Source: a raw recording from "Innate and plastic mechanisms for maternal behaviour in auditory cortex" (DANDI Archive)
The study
Mouse pups away from the nest emit ultrasonic distress calls, and virgin females can learn to retrieve them while co-housed with a mother and litter. The authors imaged excitatory or inhibitory neurons in female auditory cortex during pure tones, recorded pup calls and tempo-morphed calls, to ask how much call sensitivity is innate and how pup experience and oxytocin shape it.

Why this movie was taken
Mouse NV120 (C57BL/6) is a pup-naive virgin, never co-housed, imaged on three consecutive days as a control for repeated exposure to calls under the microscope. This is day 1. Prototypical calls (with the most common interval between syllables) were played; the file label lists 71b, j6a and 61f. Sound times are not stored. One grey panel shows two-photon calcium signal in excitatory neurons, brighter as calcium rises with firing; the indicator is not named. The clip runs 0 to 58.11 s, about 0.26 s per frame, from raw frames 125-358 of 1220. A 7-frame (1.8 s) running mean and spatial smoothing blur fast events; flickering grain is photon noise. Contrast is fixed; motion and bleaching are uncorrected; scale is not recorded and orientation is uncertain.

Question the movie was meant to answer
Does calcium signal change in excitatory cells while prototypical calls are played to a naive female, and if so in which cells, when and how often?

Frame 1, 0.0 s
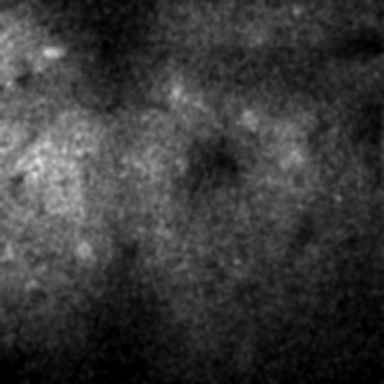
Excitatory neurons in the auditory cortex of a pup-naive female are expressing a calcium indicator, so each spike burst that opens voltage-gated calcium channels should brighten the cell body, then fade over a second or so as pumps clear the calcium. Most of the signal here is neuropil, the diffuse felt of dendrites and axons, with only a few compact brighter spots that are probably somata or thick processes. Small dim discs within the felt may be nuclei that exclude indicator or unlabelled cells. The broad dark bands and the central dark patch are probably blood vessels, or the shadows of vessels nearer the surface, since blood carries no indicator and absorbs light; the uneven glow across the tissue therefore need not mean uneven firing.

In other work, auditory cortex responses to natural sounds are sparse, and pup ultrasonic calls recruit more neurons in mothers than in naive females (PMC5830453); call responses also grow while virgins are co-housed with a mother and litter, a change linked to oxytocin (PMC8387235). This recording asks what a female without that experience does when she hears prototypical calls.

At this moment one compact spot at upper left stands out clearly and the other sites sit close to the neuropil. One frame cannot separate resting brightness or strong expression from recent firing, so these spots serve as a starting level for judging later rises.

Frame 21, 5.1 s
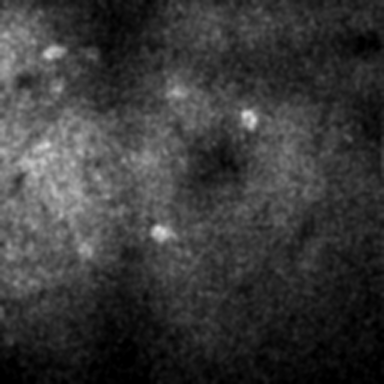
Individual excitatory neurons are now firing in turn, a few at a time rather than as a population. First, two small spots on opposite sides of the central dark patch brighten together by about 1.8 s and sink back by 3.3 s, as expected when a short burst lets calcium in and pumps then clear it. A soma-sized glow above and left of the patch also strengthens modestly, peaking near 2.6 s. By 4.4 s two other cells, one above the patch and one below it, have risen, and both are brighter still at 5.1 s. The upper one appears as a ring, which marks it as a soma with indicator excluded from its nucleus. It was faintly visible at the start and dimmed before this rise, so it may have fired earlier too.

The neuropil dims during the first second, by several percent in the upper tissue beyond the vessel-like band, as if a broader activation were ending as the clip opens. It then stays nearly level, so neither pair rides on a broad input that is visible here. Each pair could share a call-driven input or coincide spontaneously; without sound times, and with onsets blurred by averaging, the movie cannot say. The bright upper-left spot looks more like high resting signal than a discrete response.

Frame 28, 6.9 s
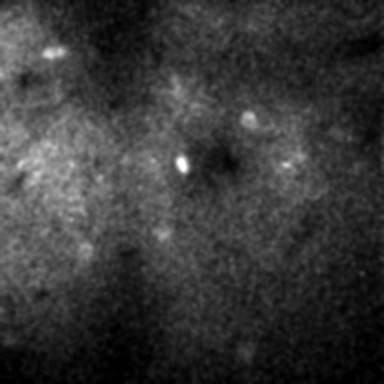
Activity has passed to a different pair of sites, so the excitatory cells are still firing a few at a time. The ring-shaped soma above the dark patch and the cell below it hold their signal until about 5.6 s, then decline as their calcium is probably pumped out; the lower one fades closer to the neuropil. As they fall, a compact spot on the left edge of the patch appears by 6.1 s and climbs to become the brightest object in the field, followed from about 6.4 s by a weaker one across the patch. The left spot is at the place that brightened near 1.8 s, so that structure is probably firing again, and more strongly. The weaker one lies beside the earlier right-hand spot, which itself brightens only slightly, so the pair is not simply repeating.

The stronger spot is small, elongated and ringless, so it could be a thick dendrite rather than a whole soma. Averaging would turn even a single burst into such a ramp. A slight depth shift could contribute, since some resting detail also changes, but nearby neuropil shows no comparable rise. Call-driven and spontaneous firing remain inseparable.

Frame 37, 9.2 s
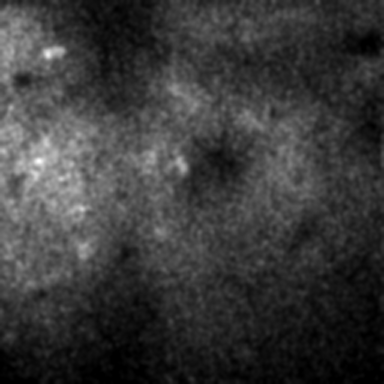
The active excitatory cells fall quiet together, and as they do the upper neuropil brightens broadly. The spot on the left edge of the dark patch stays brilliant until about 7.7 s, drops sharply by 8.2 s and is only a faint streak by 9.2 s. This is the fall expected when a burst ends and pumps clear its calcium, though averaging stretches its timing. Its weaker partner across the patch is lost in the neuropil by about 8.2 s, while the ring-shaped soma and the cell below the patch finish their slower decline.

From about 8 s the neuropil beyond the vessel-like band, well above the patch, gains about 13% by 9.2 s, and the left neuropil gains a few percent, with a few points sharpening there. The neuropil pools many dendrites and axons, so this fits a shared synaptic input too weak or too dispersed to bring out single somata; it could be a call response, though no sound time confirms it. The tissue below the patch and the patch itself do not brighten, which argues against a change in the whole field's light. The resting texture keeps its pattern, so movement is a poor explanation for the broad rise, though slight depth changes may affect the ring's fading into a streak.

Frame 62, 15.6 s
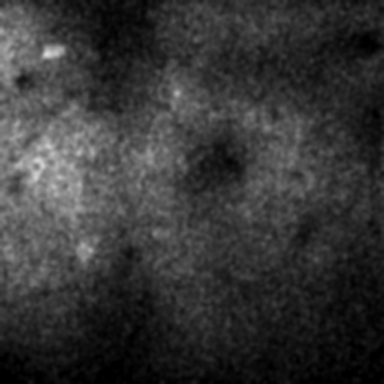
The broad neuropil activation ends, and one very small structure then fires strongly. The upper neuropil peaks near 9.5 s and is back at its resting level by about 11 s, a course that averaging would lengthen. At the inner edge of the bright left neuropil, a point is faint at 10.2 s, brilliant at 11.3 and 12.3 s, and gone by 13.6 s. Its calcium probably rose during a short burst and was then cleared. The point is much smaller than the ring-shaped soma and has a faint tail at 11.3 s, so it is more likely a dendrite or axon cut in cross-section than a cell body. A weak streak below it is raised from about 9.5 to 13 s without a sharp peak, so it overlaps the end of the neuropil rise and may be a weakly active cell or process.

The streak beside the central dark patch lingers faintly and then fades. Above and left of the patch, a compact point stands out by 13.6 s, and in the left neuropil the earlier bright point gives way to a small ring; either could be a depth shift rather than firing. The left neuropil rises again by about 4% near 13.5 s, more weakly. The first rise is a candidate for a shared, possibly sound-driven input; strong calcium signals in single cells remain sparse.

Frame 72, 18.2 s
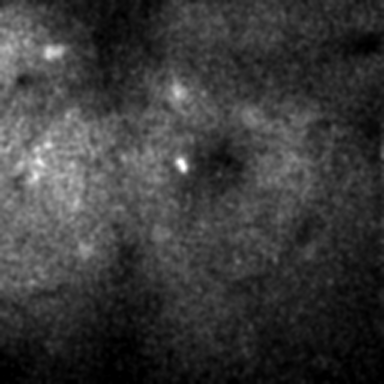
The small process on the left edge of the central dark patch lights up again, about 11 s after its last strong rise and at least the third time in the clip, so this may be an excitatory neuron that bursts repeatedly. It is indistinguishable from neuropil at 16.4 s, faint at 16.9 s and brilliant by 18.2 s, with the same elongated, ringless shape as before. The ramp lasts about as long as the averaging window, so calcium could have entered almost at once.

Above and left of the patch, the compact point broadens into a brighter, soma-sized glow from about 17.4 s, perhaps weaker firing in that cell. Over the same seconds the neuropil around and below the patch brightens by roughly 7 to 8%, so some dispersed input may be arriving too.

A depth shift remains a rival. The small ring in the left neuropil breaks into separate points as the process returns, and vessel-like profiles change. However, the fine texture of the left neuropil keeps its pattern, so the focal plane has probably not moved far. Recurrence alone does not show a response to calls.

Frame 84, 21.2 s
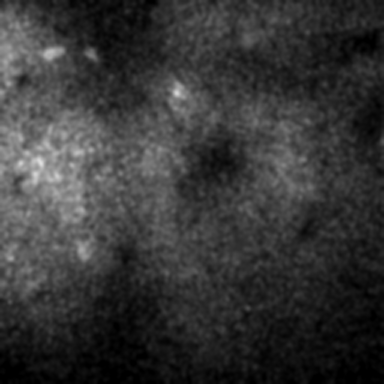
The upper neuropil activates broadly for the second time in view, about 10 s after its last peak, while excitatory firing again passes through one small site after another. The neuropil beyond the vessel-like band starts to brighten by 18.2 s, gains nearly a fifth by about 19.6 s and is mostly back by 21.2 s. Many dendrites and axons sharing an input would give such a rise. A repeat at this interval makes a regularly presented sound plausible, though sound times are missing.

The process on the left edge of the central dark patch holds its brightness until about 18.7 s, then fades into the neuropil by 20.7 s, as expected if pumps clear calcium after a short burst. A tiny point at the far left, beside a small dark profile, appears by 18.7 s, peaks around 19.5 to 20.2 s with the neuropil and is gone by 21.2 s; it is probably a dendrite or axon sharing that input. From 20.7 s another faint spot emerges near the bright upper-left one, too late to fit as well. The soma-sized glow above the patch dips by 19.7 s and recovers, perhaps renewed weak firing.

A small ring is again visible in the left neuropil at 19.7 s, so slight depth changes may contribute, but the unchanged tissue texture makes them an unlikely cause of the broad rise.

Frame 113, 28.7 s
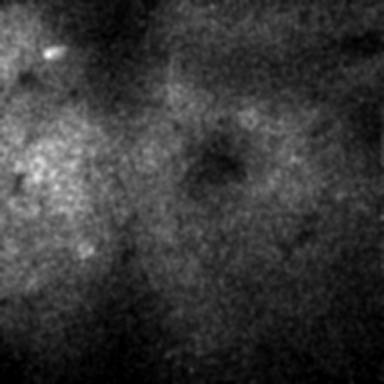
Excitatory activity thins further: two sites fade, and only one very small structure adds a clear brief transient. The faint spot beside the bright upper-left one lasts to 22.5 s and is gone by 25.1 s, while the soma-sized glow above the dark patch sinks over the same seconds, as expected if pumps are clearing calcium without new bursts. At the inner edge of the left neuropil, a point absent at 23.8 s is sharp at 25.1 and 26.1 s and gone by 27.4 s. It is probably a dendrite or axon, but it lies apart from the one that fired near 11 s, so it is a separate process. Its duration matches the averaging window, so even a single bright frame could have produced it.

The upper-left spot becomes brighter and concentrates at one end, so it may be firing weakly or changing depth. The faint ring now appearing above and right of the dark patch is at the place of the soma that fired near 5 s; weak calcium entry or a depth shift could reveal it, since the patch's outline changes too. From 22 s the neuropil settles to its lowest, flattest level so far, so no shared input is apparent in these seconds.

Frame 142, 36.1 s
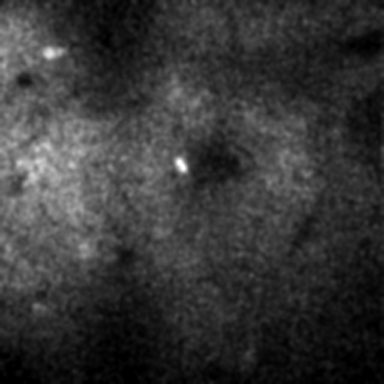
The neuropil activates broadly once more, and later the process on the left edge of the central dark patch brightens strongly for the third time. The upper neuropil gains about 12% to peak near 30.0 s and is back by 31.5 s, again about 10 s after its last peak; the left neuropil gains about 6%. This regular repeat favours a timed input such as a sound, still unproven. The ring-shaped soma above and right of the patch is most visible during this rise and fades after about 30.3 s, so it may share that input weakly.

The process follows a different schedule. It shows as a faint streak from 31.2 s, is barely above neuropil at 34.8 s and is brilliant at 36.1 s. Visible faintly before it flares, it was probably already near the focal plane, which favours calcium entry over simple re-entry into focus, though the dark profile below the upper-left spot also sharpens. The gaps between its strong flares, about 11 s and then 18 s, do not match the neuropil's interval.

Before this flare, a tiny dendrite or axon within the left neuropil, separate from those active near 11 and 25 s, is bright at 33.5 s, weaker at 34.8 s and gone by 36.1 s, as if calcium were being cleared after a burst.

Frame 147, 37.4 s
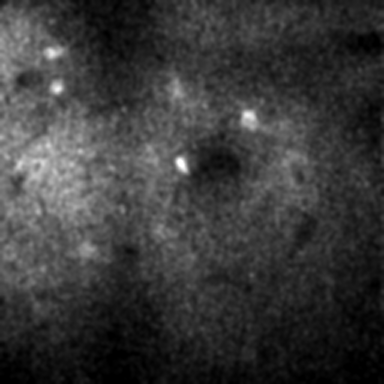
Two more excitatory sites join the process on the left edge of the central dark patch, so activity now overlaps at several separated points. Above and right of the patch, the soma that showed as a ring near 5 and 30 s is barely above neuropil at 36.4 s, distinct by 36.9 s and bright by 37.4 s. A smaller spot below the upper-left one rises almost in step. Spike bursts letting in calcium would explain both, and averaging could stretch abrupt onsets into these ramps. The soma shows no clear dark nucleus at this brightness, perhaps because bright cytoplasm above or below hides it.

The process stays brilliant, so its calcium has not yet visibly cleared. Near-synchronous onsets allow a shared input, but also chance or a depth shift: the dark profile beside the smaller spot widens and blurs, and a faint lower-left point fades. The soma's strong, local rise favours firing there. Neuropil around the patch brightens by several percent over the same second while the upper neuropil, which produced the earlier regular rises, gains only slightly. Any dispersed input here is therefore weaker and differently placed, and it comes about 7 s after the last regular rise.

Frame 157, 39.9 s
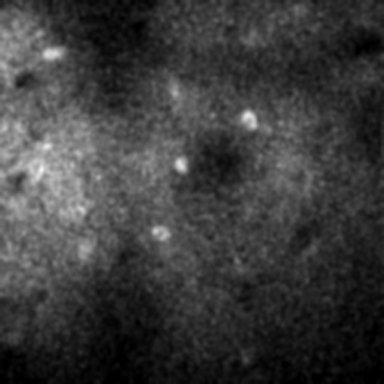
Excitatory activity passes from the earlier trio to the cell below and left of the central dark patch, as the upper neuropil rises broadly again. That cell was only a faint smudge through 39.4 s and stands out as a ring at 39.9 s. Such a step within half a second, despite the averaging, fits a strong calcium entry just beginning, and the dark centre marks a nucleus without indicator. It lies where the cell below the patch fired near 5 s, so it is probably the same neuron.

From about 38.7 s the upper neuropil climbs, gaining some 15% by 39.9 s, about 10 s after its last rise. The cell's onset falls within this climb, so a shared, regularly timed input, possibly a call, is plausible for it.

Meanwhile the small spot below the upper-left one is nearly gone by 39.2 s, whereas the process on the patch's left edge stays brilliant until about 39.2 s and then dims. These different decay times suggest separate bursts of different length rather than one shared event. The soma above and right of the patch peaks near 38.3 s and, as it dims, reveals a dark centre. A small depth shift may help expose both rings, but the tissue texture is otherwise unchanged.

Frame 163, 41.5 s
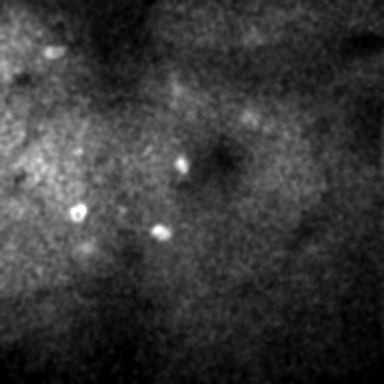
Two excitatory somata now fire almost together at the crest of a broad neuropil rise, making this one of the clearest co-activations so far. At the lower inner edge of the left neuropil, a cell barely distinguishable until about 39.7 s shows as a ring by 40.2 s, is among the brightest objects by 41.0 s and stays there to 41.5 s. Its dark nucleus persists at first while the cytoplasm brightens, as expected if spikes admit calcium into a soma already in focus. The cell below and left of the central dark patch climbs in parallel and its nucleus is largely masked, perhaps by bright cytoplasm above or below it.

The upper neuropil is highest near 40.2 s, about 10 s after its previous peak, and the left neuropil is raised by about 6%; both have largely fallen by 41.5 s, while the somata are still bright. Slower somatic calcium after a shared, regularly timed input would give this order. That makes this pair the best candidate so far for a call response, though sound times are missing and chance remains open.

The soma above and right of the patch sinks close to neuropil, probably as its calcium is cleared. The process on the patch's left edge brightens again, so its dimming was only partial, and a renewed burst is likely; opposite changes in separate cells argue against a common focus shift.

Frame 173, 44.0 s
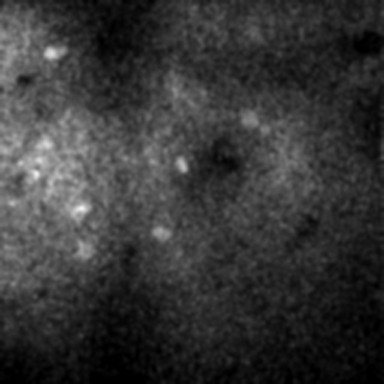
The two excitatory somata that fired together are now recovering together, and neither shows a second strong rise. The ring-shaped cell at the lower inner edge of the left neuropil and the cell below and left of the central dark patch both dim from about 41.7 s, yet remain above neuropil at 44.0 s. This gradual fall, slower than their rise, fits calcium being pumped out and indicator releasing it after a burst. The parallel decline is compatible with one shared input, but similar clearance after coincidental bursts would look the same.

The process on the patch's left edge stays bright longer, then weakens by 44.0 s, so its firing probably ended later. In the left neuropil, the tiny dendrite or axon that was active near 33 s sharpens again by 42.0 s and is lost by 43.3 s, while two other points farther left emerge from 42.8 s.

The ring's lower rim fades more than its upper edge, so a depth shift may contribute. The broad neuropil rise is over by about 42 s and its level stays flat afterwards, so the somatic signal outlasts it by at least two seconds.

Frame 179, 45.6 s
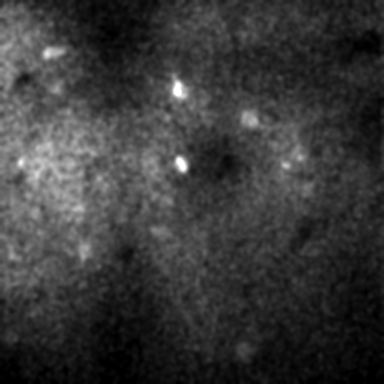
The cell above and left of the central dark patch fires strongly while the trio active together near 37 s rises again. The faint glow there brightens from about 44.2 s into a teardrop-shaped body that is brilliant by 45.1 s. It lies where the soma-sized glow rose more weakly near 2.6, 18 and 21 s, so this is probably that cell in its strongest burst so far. Its thin upward extension suggests a small soma or a thick dendrite with a branch, and its steep local rise fits a burst admitting calcium.

The process on the patch's left edge flares from about 45.1 s, so its weakening at 44.0 s was a dip, not the end of its activity. The soma above and right of the patch brightens modestly and the spot below the upper-left one reappears faintly. Two tiny points emerge across the patch by 45.6 s, the upper at the site that fired near 1.8 s and the lower at the site that fired near 7 s. The two previously co-active somata continue toward neuropil level.

Recurrence of the trio could reflect shared input, perhaps a call. However, the dark profile beside the upper-left spot blurs as it did then, so return to the same depth could expose the same structures. Neuropil rises by only a few percent around and below the patch, and this falls between the regular rises of the upper neuropil.

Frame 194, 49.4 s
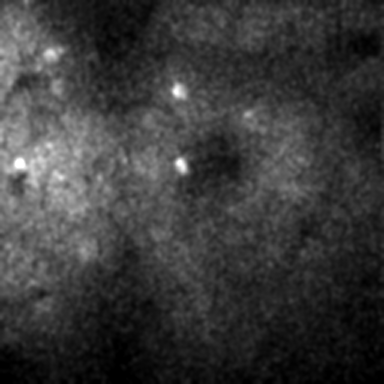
Excitatory firing passes from cells around the central dark patch to a small site at the far left, and the upper neuropil begins another broad rise. The teardrop-shaped body stays brilliant until about 46.5 s, fades to a weaker glow by 47.6 to 48.1 s, then brightens again by 49.4 s, as expected if pumps clear calcium after one burst and a second readmits it. Across the patch, the upper of the two tiny points peaks near 46.8 s and is lost by about 48.5 s, while the soma above and right of the patch sinks. The process on the patch's left edge outlasts them, dimming only slightly by 49.4 s; more than three seconds of brightness exceeds the averaging window and suggests prolonged or repeated firing.

The far-left point is weakly visible near 46.5 s, barely distinct at 47.6 s, jumps within half a second around 48.1 s and then holds its level to 49.4 s. It is well apart from the far-left point that fired near 19 s, so it is another process or a small soma. A dark profile opens beside it, so a depth shift may contribute.

From about 48 s the upper neuropil climbs by some 10%, close to 10 s after its last rise began, and the left neuropil follows. This renewed, regularly timed rise suits a shared input, but the staggered cells around the patch do not follow it closely.

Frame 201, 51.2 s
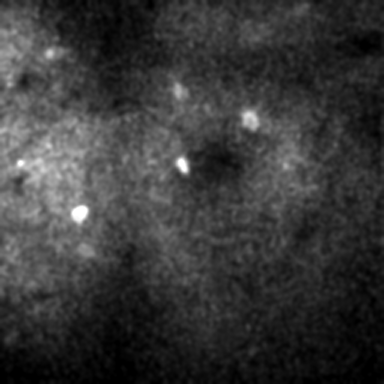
Two excitatory somata begin firing in sequence at and just after the crest of a broad neuropil rise. At the lower inner edge of the left neuropil, a cell barely discernible at 49.7 s shows as a ring by 49.9 s and is the brightest object by 50.7 s. Spikes probably admitted calcium abruptly, since averaging alone could stretch a sudden onset this far; the filled-in nucleus may reflect display saturation or bright cytoplasm above and below it. It sits where the ring-shaped cell fired near 41 s, so it is almost certainly the same soma, and its two onsets are about 10 s apart.

The upper neuropil peaks near 50.2 s, also about 10 s after its last crest, and falls back by 51.2 s; the left neuropil is raised by several percent. A soma that twice starts firing at this point of a regular neuropil rise is a strong candidate for a response to a timed sound, although sound times are not recorded.

The soma above and right of the patch follows, distinct by 50.7 s and ring-shaped by 51.2 s, a lag of somewhat under a second that allows the same input or chance. The far-left point and the teardrop-shaped body subside. The process on the patch's left edge strengthens again, so its dimming was partial. The upper-left dark profile narrows, but tissue texture stays in register, favouring real firing.

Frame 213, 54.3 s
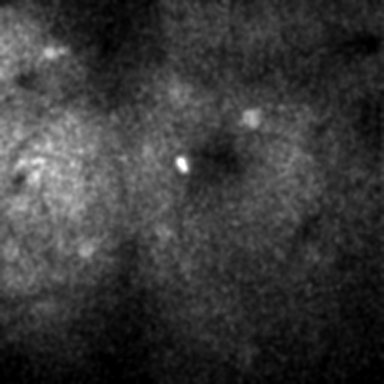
The two excitatory somata that fired in sequence now recover in sequence. The soma at the lower inner edge of the left neuropil stays brilliant to about 52.0 s, is still a clear ring at 52.2 s and falls close to neuropil by about 53 s. Its bright phase lasts about 2.3 s, a little longer than the averaging window, and its fall is faster than after its burst near 41 s, so this was probably a briefer burst in the same cell. The fainter glow just below stays nearly level throughout, so it is probably a separate cell that did not share this event. The soma above and right of the dark patch peaks around 52.2 s and fades gradually, more like calcium being pumped out and indicator releasing it. Across the patch, the lower of the two tiny points that rose near 45.6 s brightens and fades in step with that soma, perhaps a process sharing its input.

The process on the patch's left edge remains brilliant, having stayed high since about 45 s apart from one partial dimming. Repeated firing could keep its calcium raised, but so could a high resting signal held in focus. The teardrop-shaped body sinks to a diffuse glow. Fine strands sharpen in the left neuropil, probably from a small depth shift. The broad neuropil rise is over by about 51.5 s and no other clear one follows here.

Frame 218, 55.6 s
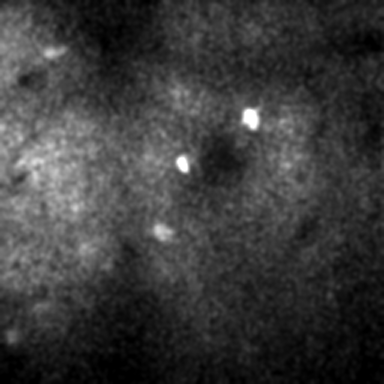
The soma above and right of the central dark patch fires again before its last response has fully cleared. Still dim at 54.3 s, it climbs to become brilliant by 55.6 s, its strongest rise so far, probably because a new burst adds calcium to what remained. Its dark centre shows through about 55.0 s and then fills in, and a thin stub, perhaps the base of a dendrite, emerges as it brightens.

The cell below and left of the patch starts as a faint glow and rises more weakly, clearly from about 55.0 s. These two rose together near 5 s, but near 41 s the lower one was active while the upper one faded, so their pairing is loose. Their overlap allows shared input, possibly a call, or chance. This is about 5 s after the last regular rise of the upper neuropil, which stays low, so it does not fit that schedule.

The process on the patch's left edge stays brilliant. Neuropil around the patch begins to brighten by a few percent by 55.3 s, and a small body at the far lower left starts to emerge from about 55.0 s. Fine strands in the left neuropil blur, the soma-sized glow at its lower edge weakens and the upper-left dark profile widens, so a shift of the tissue contributes.

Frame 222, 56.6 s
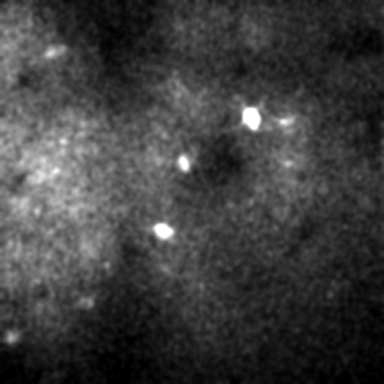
The cell below and left of the central dark patch now catches up with the soma above and right of it, so two separated excitatory cells are strongly active together, this time within a broad brightening of the left and central tissue. The lower cell climbs steadily and is brilliant by 56.3 s. The upper soma stays saturated, and two thin stubs now stand out from its top. These are probably proximal dendrites, where back-propagating spikes can also admit calcium, although better focus would expose them too.

The left neuropil gains about 8% over this second, the tissue below about 7% and that around the patch a few percent, while the upper neuropil gains far less. This is the largest left rise of the clip, and it comes off the roughly 10 s schedule of the upper neuropil. The tissue also shifts sideways by about a tenth of a soma width and its fine texture changes, so the animal probably moved. Movement or arousal could raise activity across the network, or the motion could bring brighter tissue into view; a call response is less favoured here.

Beside the upper soma, a small spot appears from 55.8 s and strengthens, at a new site. A point below it sharpens where the lower of the two tiny points stood near 45.6 s. Two small bodies at lower left brighten too.

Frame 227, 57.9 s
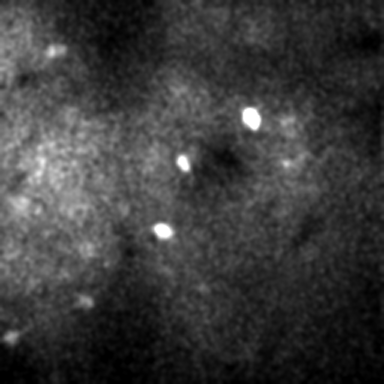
The three brightest excitatory sites hold their calcium high together while the broad brightening around them subsides. The soma above and right of the dark patch has been brilliant since about 55.3 s, longer than the averaging window, which suggests continued firing or slow clearance. The cell below and left of the patch has been brilliant for less time, so one burst could still explain it. Display saturation would hide a partial decline in either, and neither recovery is seen.

The left neuropil is highest near 56.7 s and loses about half of its rise by 57.9 s, while the tissue below the patch fades more slowly. Two soma-sized bodies at lower left, one almost at the edge of the field, reach their brightest near 57.2 s, so several cells outside the main group were recruited or carried into focus.

The stubs above the upper soma fade while its body stays bright. Thin dendrites can clear calcium faster than a soma, but tissue movement is at least as likely: the fine texture is still displaced from its earlier position, and points in the left neuropil give way to a short streak. The small spot beside that soma also spreads into a weak arc and fades, while the point below it persists. The relation of this late, wider activity to calls is unresolved.

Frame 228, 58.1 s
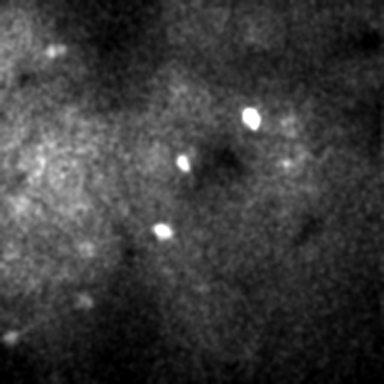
The bright excitatory cells do not visibly change in this last quarter second: the soma above and right of the central dark patch, the cell below and left of it and the process on the patch's left edge all keep their calcium high. Neighbouring frames share most of their averaging window and these sites are saturated, so a burst ending now would barely show. The left neuropil keeps slipping back from its late rise, and the smaller lower-left bodies dim slightly. The clip therefore closes without revealing how any of the three recovers.

Across the minute, strong calcium rises in this naive female were confined to a few somata and small processes, several of them active repeatedly in changing combinations. The neuropil did change: in the upper tissue it rose by about 12 to 19% at five regular moments, near 9.5, 19.6, 30.0, 40.2 and 50.2 s, and a left-neuropil soma twice fired at such a moment. Sparse somata beside a more reliable neuropil response is a pattern known for sensory stimuli in visual cortex (PMC5519560). The regular 10 s interval makes playback of calls a likely cause, but without sound times the movie cannot confirm it, and most somatic events do not follow that schedule.

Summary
Excitatory neurons in this naive female's auditory cortex carry a calcium indicator, so spike bursts brighten a cell until calcium is pumped out. Two kinds of activity appear. The upper neuropil rose broadly, by about 12 to 19%, near 9.5, 19.6, 30.0, 40.2 and 50.2 s, a steady interval of about 10.2 s, with smaller rises in the left neuropil. Strong signals in single cells were sparse. A process beside the central dark patch, probably a vessel or its shadow, flared near 2, 7 and 18 s, then at 36 s; from about 45 s it stayed mostly bright. Between about 21 and 31 s somatic activity was scarce. The soma above and right of the patch fired near 5, 38, 52 and 55 s, the cell below and left of it near 5, 41 and 56 s, and a left-neuropil soma near 41 and 51 s. From about 56 s the two patch somata were saturated, the left neuropil rose off schedule and the tissue shifted slightly; the clip ends before recovery. Before that the tissue texture stayed in register, so depth shifts explain little of the broad rises, though they may shape small events.

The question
The movie answers most of this. Calcium signal does change in a naive female: against the starting level at 0.0 s, the process stands out at 18.2 s, two somata at 39.9 s, a left-neuropil soma at 51.2 s, and both somata beside the patch at 58.1 s. The process rose at least five times, the upper-right soma five counting a modest rise near 46 s, the lower-left cell three times and the left-neuropil soma twice strongly. Whether calls drove this is not proven, because sound times are absent. The best candidates are the regular neuropil rises and the left-neuropil soma, whose two strong onsets, about 39.7 and 49.7 s, both fall within them; it was also faintly raised near 10 and 20 s but not 30 s. The upper neuropil rises, more weakly, at the same point of the same 40-frame cycle in another recording of this field that day, as a fixed playback schedule would predict. The process and the upper-right soma mostly ignore this schedule and look spontaneous or differently driven.

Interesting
The neuropil repeats every 10.2 s while most somata do not. Many axons and dendrites may share a reliable call input that seldom makes local cells fire; in visual cortex, neuropil responses are more reliable than somatic ones (PMC5519560). I am confident of the rhythm and moderately confident that it is sound. Recovering the playback times, and a silent recording, would test it.

The broad rise near 56.6 s comes off schedule and spares the upper neuropil, while the tissue moves by about a tenth of a soma width and two dim bodies appear at lower left. Arousal or movement could excite the network, but motion could expose other structures. I am sure of the shift and unsure of the cause. Motion-corrected analysis of all 1220 frames with pupil and running records would test it.

The process beside the patch is brief early and mostly bright after 45 s. It may belong to a neuron that bursts increasingly, or calcium clearance may be failing in a stressed cell. Its flares do not track the width of a nearby vessel-like profile, which weakens a focus explanation, but confidence is low. A z-stack, a calcium-independent marker and faster imaging would help.

